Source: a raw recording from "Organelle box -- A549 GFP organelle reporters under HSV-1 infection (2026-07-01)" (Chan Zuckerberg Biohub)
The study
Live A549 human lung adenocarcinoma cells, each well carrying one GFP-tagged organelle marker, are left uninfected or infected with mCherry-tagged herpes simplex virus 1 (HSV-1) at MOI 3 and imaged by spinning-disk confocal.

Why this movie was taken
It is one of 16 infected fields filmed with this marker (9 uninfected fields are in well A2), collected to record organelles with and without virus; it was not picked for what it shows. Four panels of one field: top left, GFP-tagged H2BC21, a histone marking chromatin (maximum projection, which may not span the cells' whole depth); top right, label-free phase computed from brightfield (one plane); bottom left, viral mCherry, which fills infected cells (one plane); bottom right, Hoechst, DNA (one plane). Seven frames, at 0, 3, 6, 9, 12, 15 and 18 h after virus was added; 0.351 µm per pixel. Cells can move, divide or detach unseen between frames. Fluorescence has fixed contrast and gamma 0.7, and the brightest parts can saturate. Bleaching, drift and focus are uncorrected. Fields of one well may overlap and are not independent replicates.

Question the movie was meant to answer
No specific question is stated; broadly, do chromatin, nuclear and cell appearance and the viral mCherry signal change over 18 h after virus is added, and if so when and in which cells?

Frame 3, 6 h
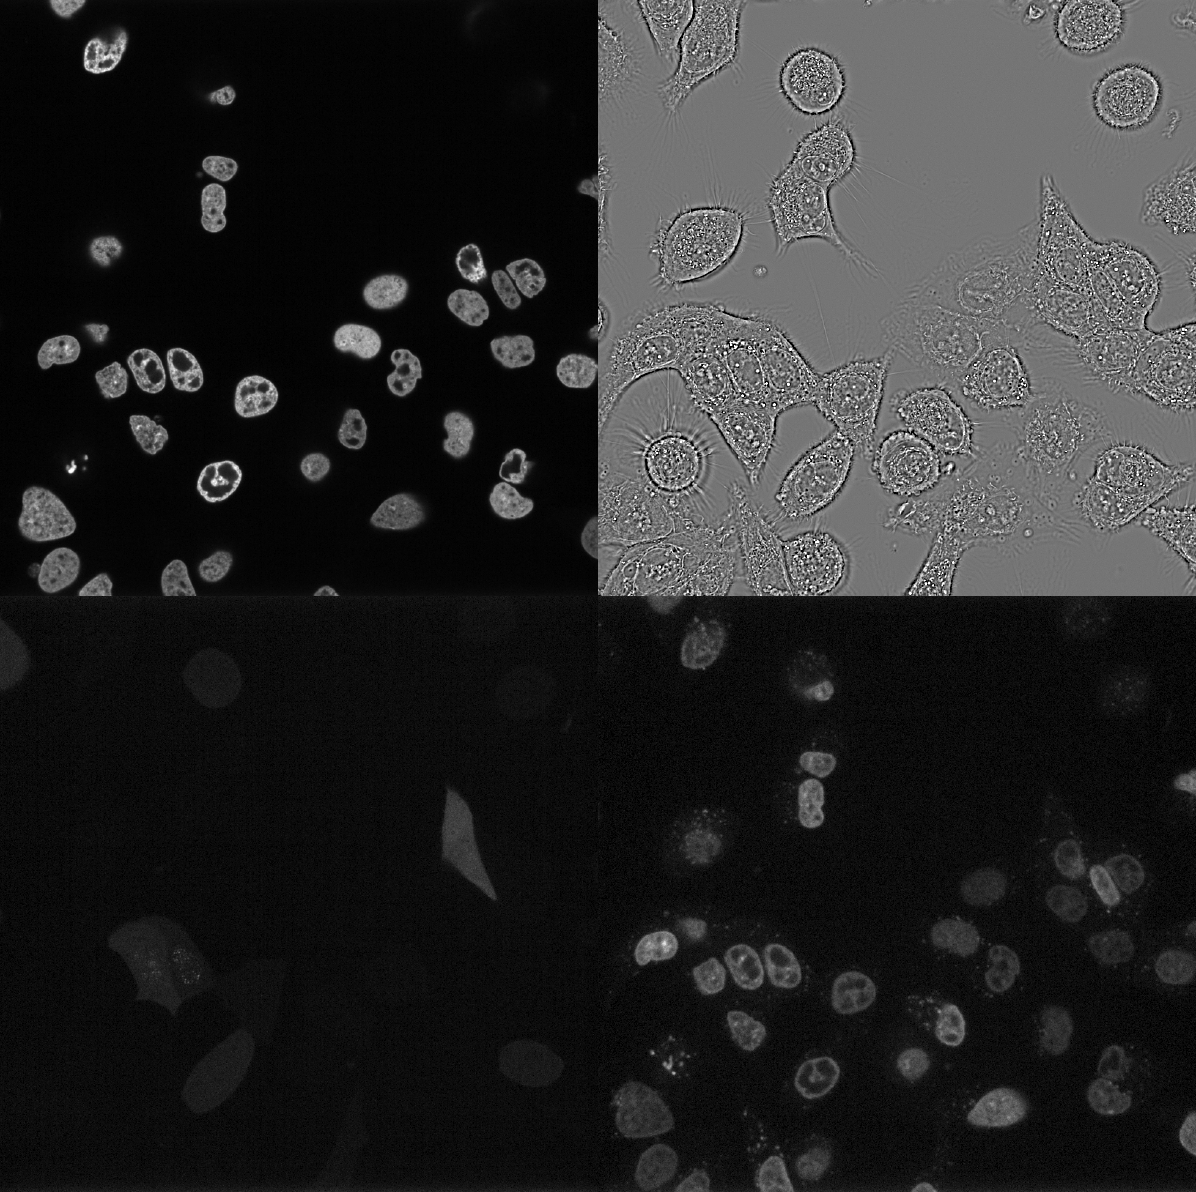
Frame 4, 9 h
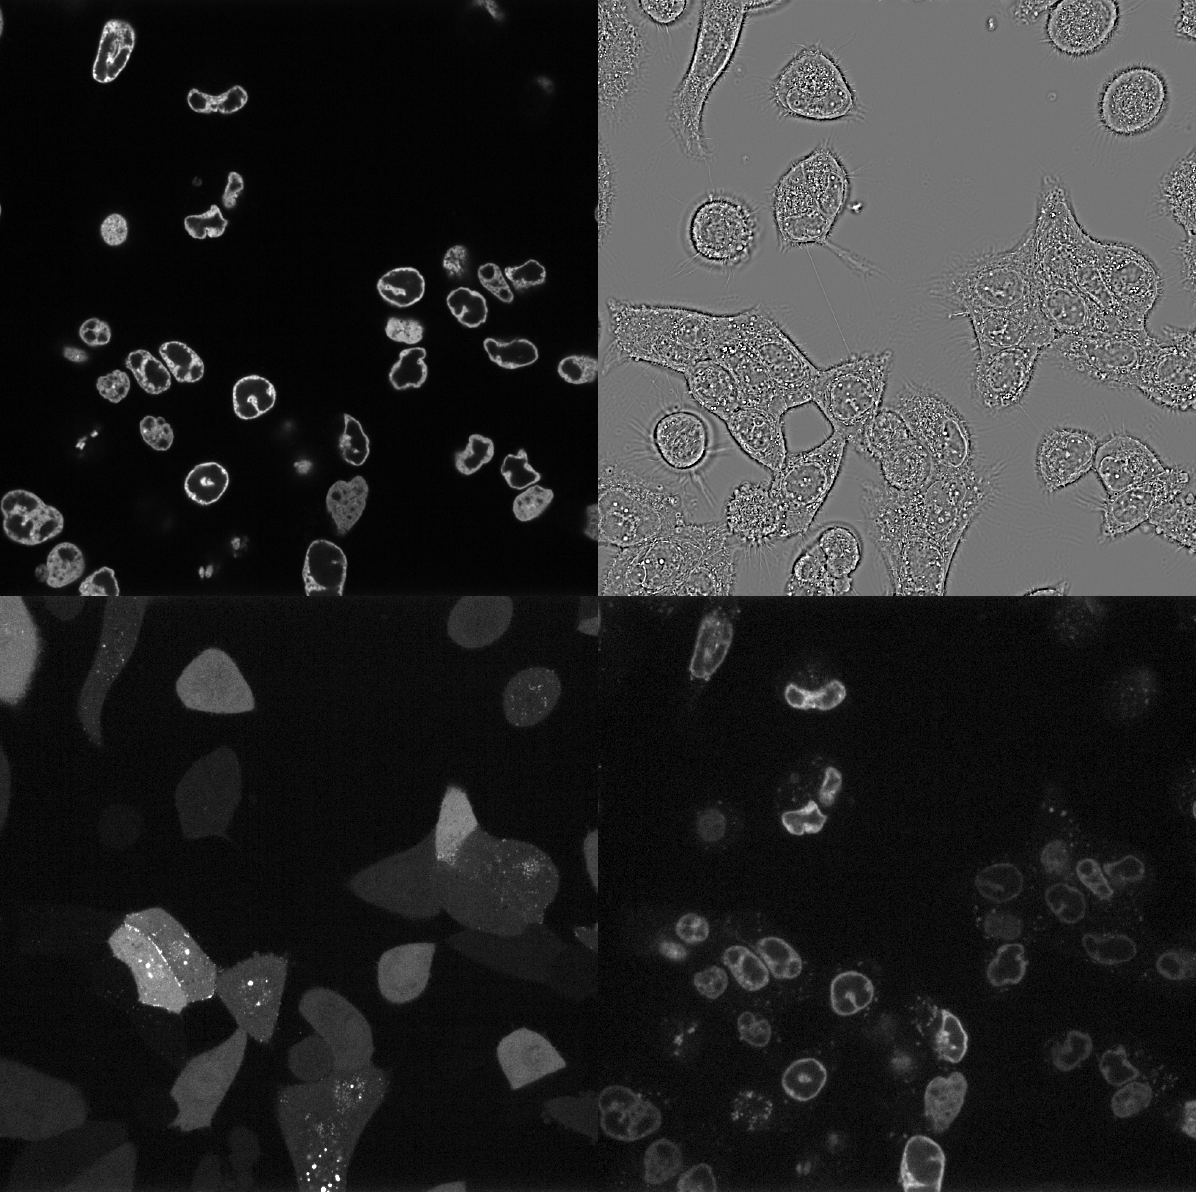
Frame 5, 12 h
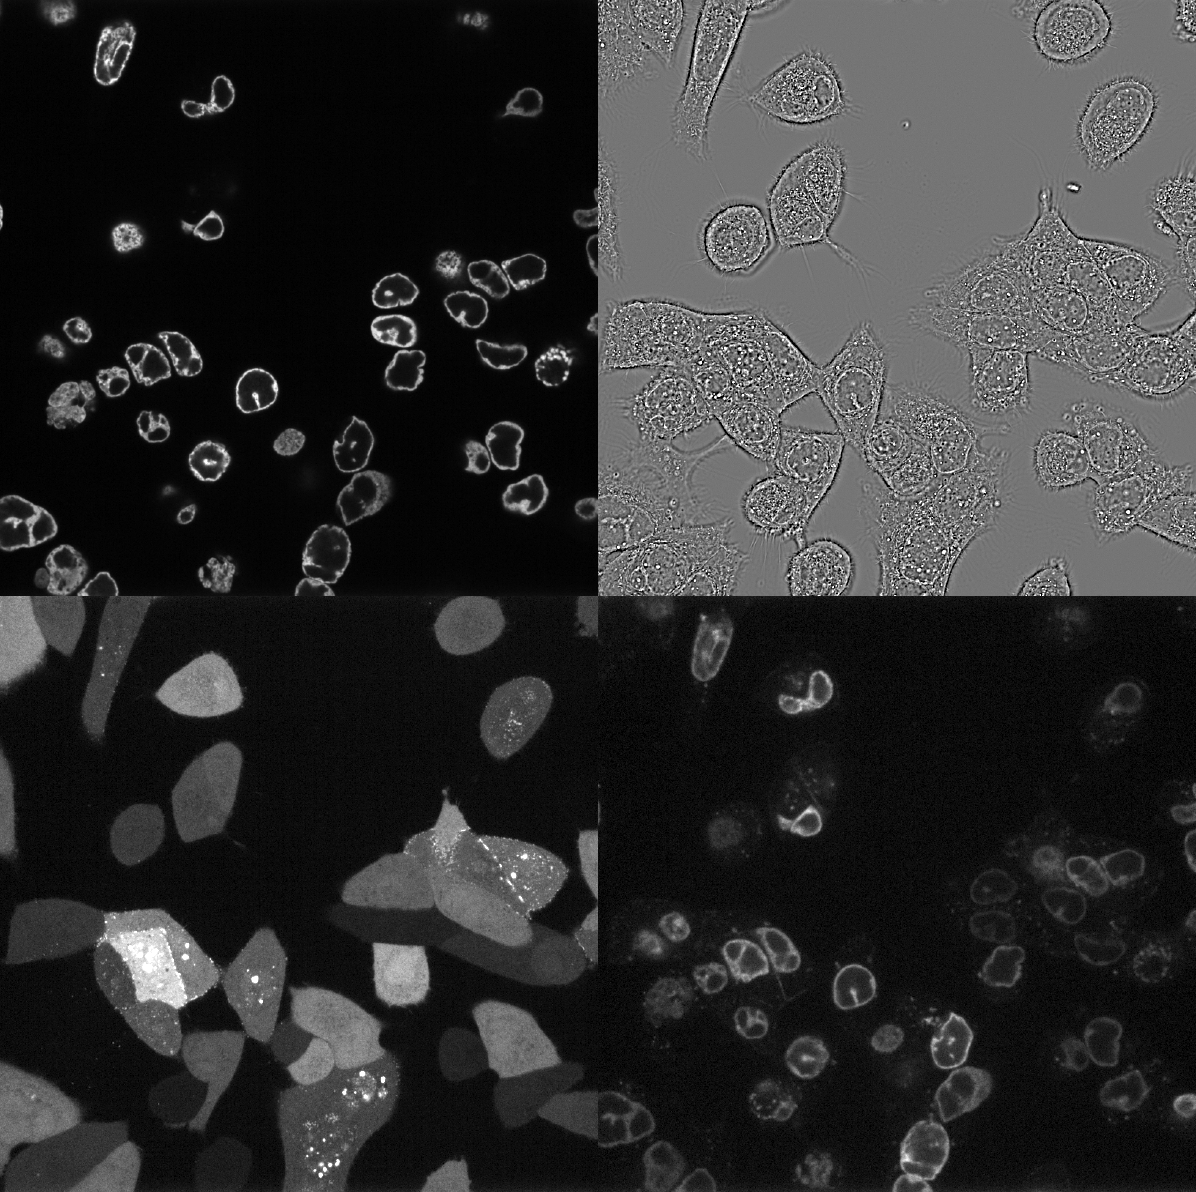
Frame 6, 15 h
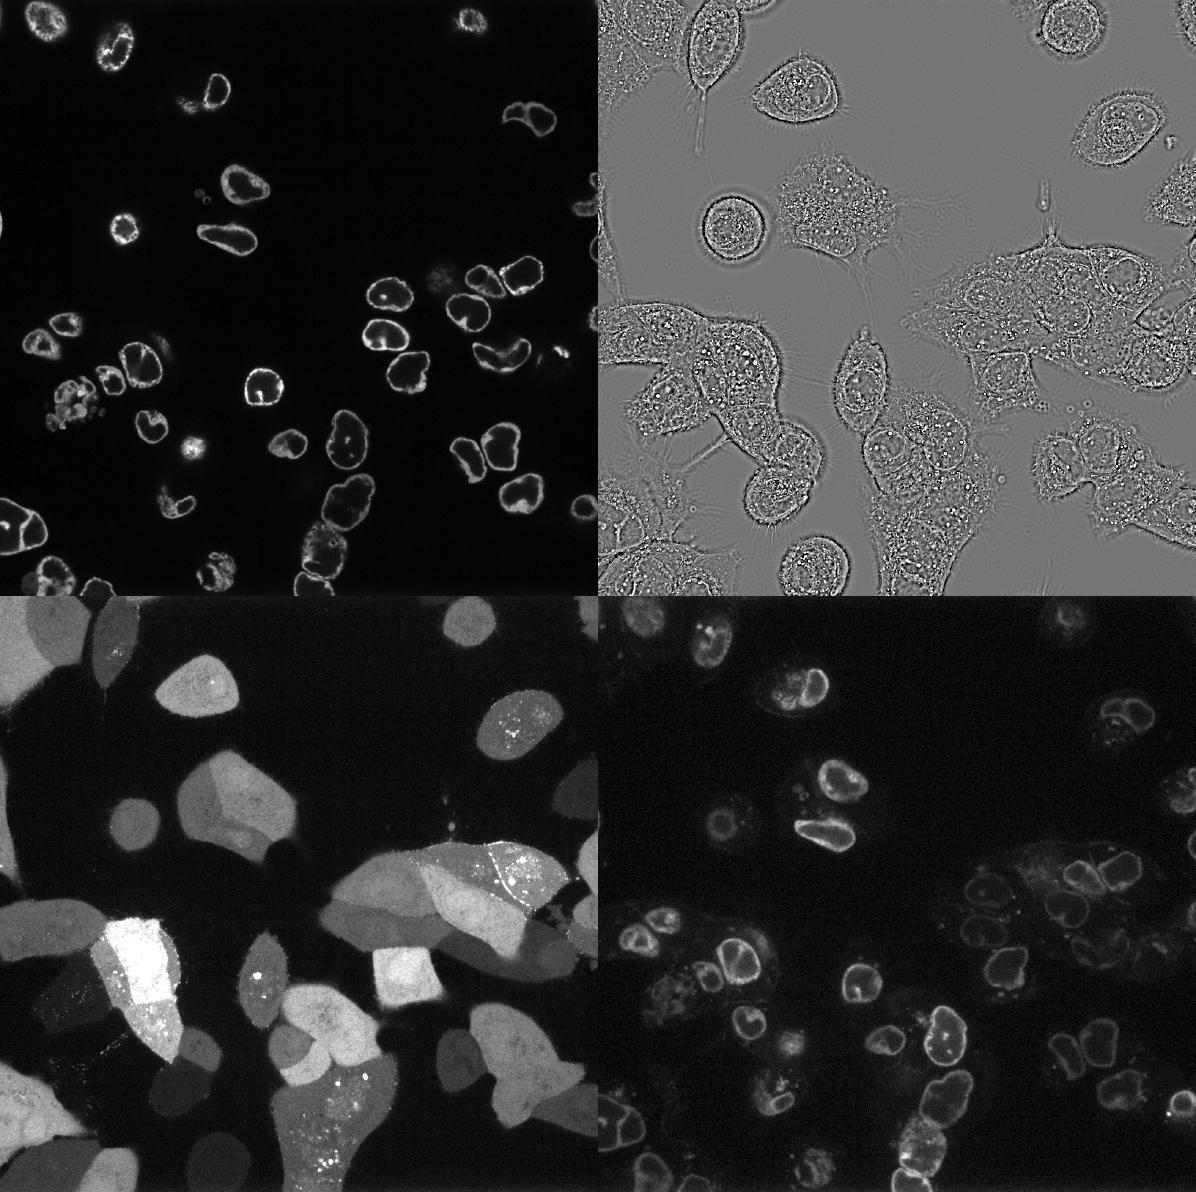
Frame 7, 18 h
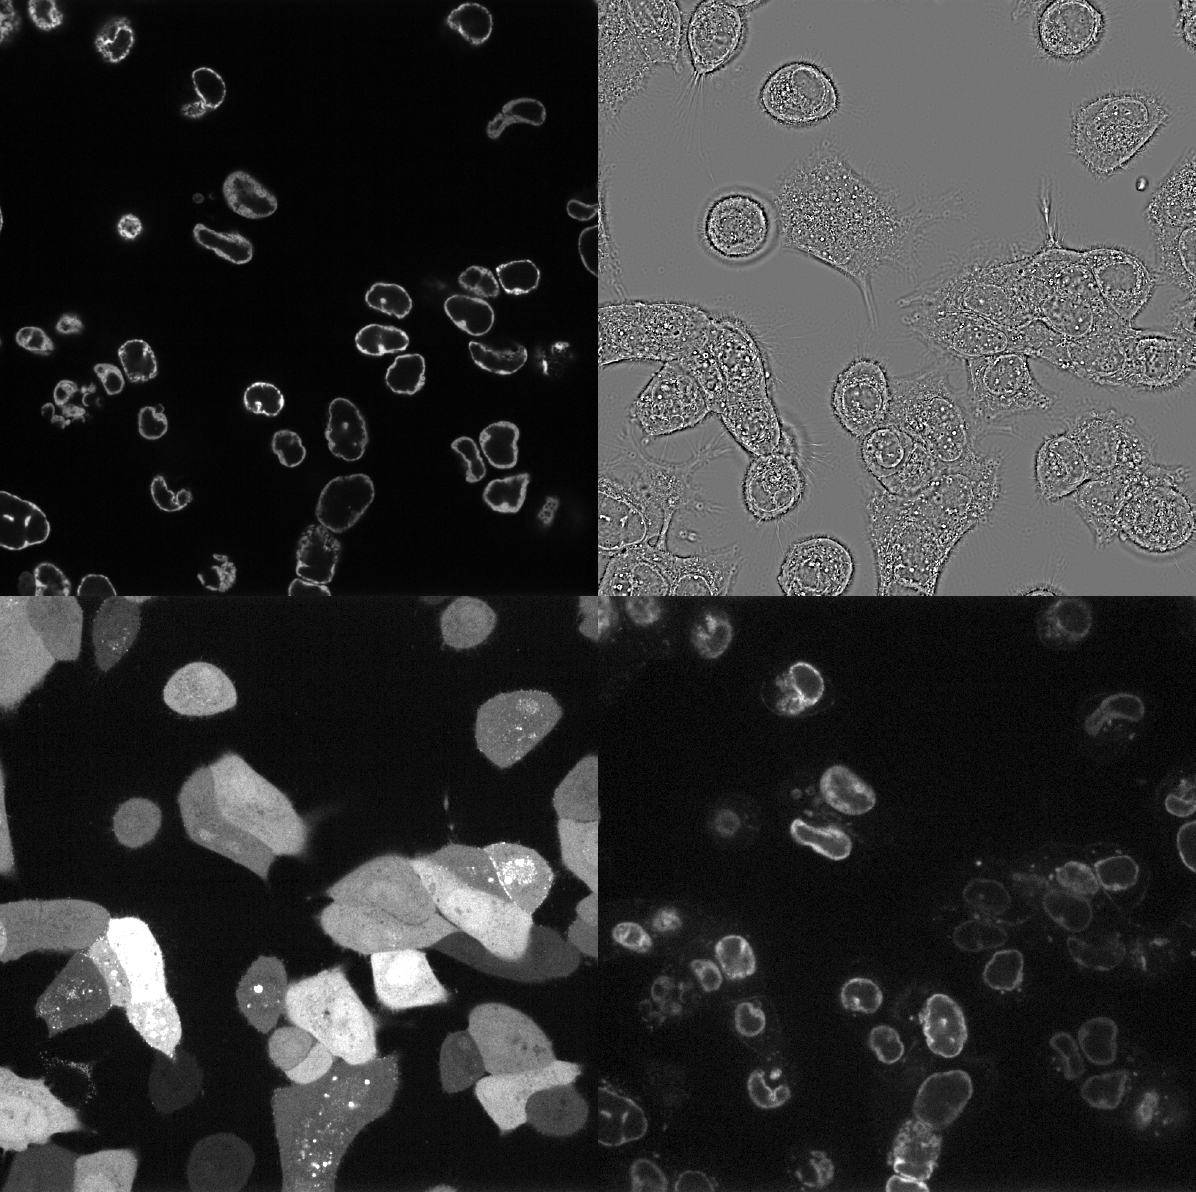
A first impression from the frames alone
Nuclei hollow out before reporter becomes abundant. The joined cells have rim-only, distorted chromatin at 9 h while their mCherry is faint; the signal becomes clear at 12 h and stronger by 15–18 h. A lower-right cell shows the same order. HSV-1 replication compartments are known to displace host chromatin. The inference is that in some cells nuclear remodelling runs ahead of reporter accumulation, so mCherry onset may understate infection time. Slow fluorophore maturation or weak promoter activity could also produce this lag.

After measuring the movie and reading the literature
Herpes-infected nuclei hollow while reporter is still faint
In some herpes-infected cells the chromatin has already been pushed to the nuclear rim while the virus's red reporter is still faint, but three-hourly images cannot show whether hollowing truly starts before the reporter does.

The proposed biology, that nuclear remodelling starts before the reporter, could not be tested properly: sampling is every 3 h, no viral protein is labelled, and the order found at onset depends on where cut-offs are set.

What was reported is there. As HSV-1 replicates, host chromatin is pushed to the nuclear rim. In the joined pair both nuclei were normal at 6 h; at 9 h the lower was rim-only and the upper distorted and partly cleared, with mCherry faint (about 7.6) and rising to 72 and 134 by 18 h. It was not absent: 634 uninfected nuclear measurements reached 1.03 at most. A lower-right cell is stronger, hollow at 9 h with mCherry at the detection limit; another there shows the opposite order.

Across four infected fields of one well, with shared nuclei removed, a strict definition of hollow gave mCherry first in 22 of 45 linked nuclei, the same interval in 22 and hollow first in 1. A sensitive definition set by controls gave 11, 36 and 4 of 51, and with a stricter mCherry cut-off 7, 40 and 8 of 55. Viewing those 8, I rejected one apparently condensing nucleus and one with nucleoli; six were really holed with mCherry at or near the limit. Two of these, one in the main field and one in B_2_1, had mCherry within the uninfected range. So most nuclei become hollow and reporter-positive within one interval, and neither event is shown to lead.

Against abundant reporter the claim does hold: with a cut-off of 20, hollowing came first in 30 of 62, same interval in 28, mCherry first in 4. This follows from choosing a high cut-off on a signal that keeps rising. Reporter at first strict hollowing ranged from 0.3 to 95.

Could processing make it? GFP is a projection and mCherry a single plane, so rounded nuclei can hide hollowing and out-of-plane cytoplasm can hide reporter; overlapping neighbours can lend mCherry. Hoechst, one plane, shows the same holes in the pair, so projection did not make them. Fixed contrast exaggerates the dark reporter.

The record reports none of this. The nearest opened paper, PMC6832731, shows chromatin marginalisation concurrent with compartment growth after ICP4 foci appear; PMC5671993 shows mCherry onset varying by over 3 h between cells. What remains is a modest per-cell relation for this reporter in A549. True early remodelling in a subset stays open at about 15%. Practically, a high mCherry cut-off understates infection time; whether a sensitive one does is unresolved.

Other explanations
(a) Remodelling truly precedes reporter expression in some cells, about 15%. For: main nucleus (51,105) is holed at 6 h with mCherry 0.6, inside the uninfected range (maximum 0.63), and 13 at 9 h; B_2_1 nucleus (434,184) is hollow at 9 h with 0.3 and only 3.3 at 18 h; four more are holed with 0.7-1.4. Against: only two are inside the control range, single-plane mCherry has a detection limit, and third lower-right cell shows the opposite order. (b) Slow mCherry maturation or weak promoter: fits the later rise, cannot be separated from (a); the record names no promoter. (c) Nucleoli, division or focus mistaken for hollowing: explains some flagged nuclei, not the pair. (d) Bright overlapping neighbours lend mCherry and inflate mCherry-first: excluding them leaves 15 mCherry first, 17 same, 0 hollow first at the strict cut-off, but 3, 27 and 7 at the sensitive one with mCherry above 1.5. (e) Display: the dark look is partly fixed contrast; brightening shows the reporter.

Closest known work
Nearest: PMC6832731 (opened, selected passages): live EYFP-ICP4 HSV-1 with Hoechst in Vero or H2B-ECFP in B cells at 5-10 min intervals; ICP4 foci at 2 hpi in Vero, chromatin marginalised concurrently with compartment growth (after about 4 h in Vero, 7.5 h in B cells). Same: chromatin displacement alongside viral protein. Differs: ICP4 fusion, other cells; no lag to a cell-filling mCherry in the passages read. PMC5671993 (opened, selected passages): mCherry onset differs by more than 3 h between cells at MOI 5; nuclear, CMV-driven reporter; no chromatin rim measure in the passages read. PMC7948757 (opened, selected passages): ICP0/gC reporters stage single cells. PMC8673650 (opened, selected passages): marginalisation at 4, 8 and 12 hpi with capsid-mCherry virus. PMC5378911, PMC5473834, PMC10373338, PMC13757682 (not opened; abstracts or openings only): HSV-1 chromatin changes. Left as new: only the per-cell relation of rim chromatin to this reporter's level in A549.

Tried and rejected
Centre/rim ratio with mean mCherry mistook a nucleolus for hollowing and was replaced by hollow-area fraction with 20th-percentile mCherry. The first count (27/22/1) double-counted nuclei: B_2_5 overlaps this field (cross-correlation 0.95 and 0.94). My earlier reading, that reporter is almost always detectable first or together and hollow-first is rare, is withdrawn: it rested on the strict hollow cut-off. The 267 of 268 hollow observations with mCherry above 0.7 are mostly late and repeat nuclei; informative are 6 h (5 of 5) and 9 h (37 of 38, or 36 of 38 at cut-off 1.0). Hoechst-based hollowing gave 16 mCherry first, 8 same, 1 hollow first at its control 99th percentile, but is a poor measure in weakly stained nuclei. A dim giant nucleus in B_2_5, hollow at 3 h, already had slightly raised mCherry (raw 3.8-3.9 against 2.8; random-disc maximum 3.8); segmentation misses it.

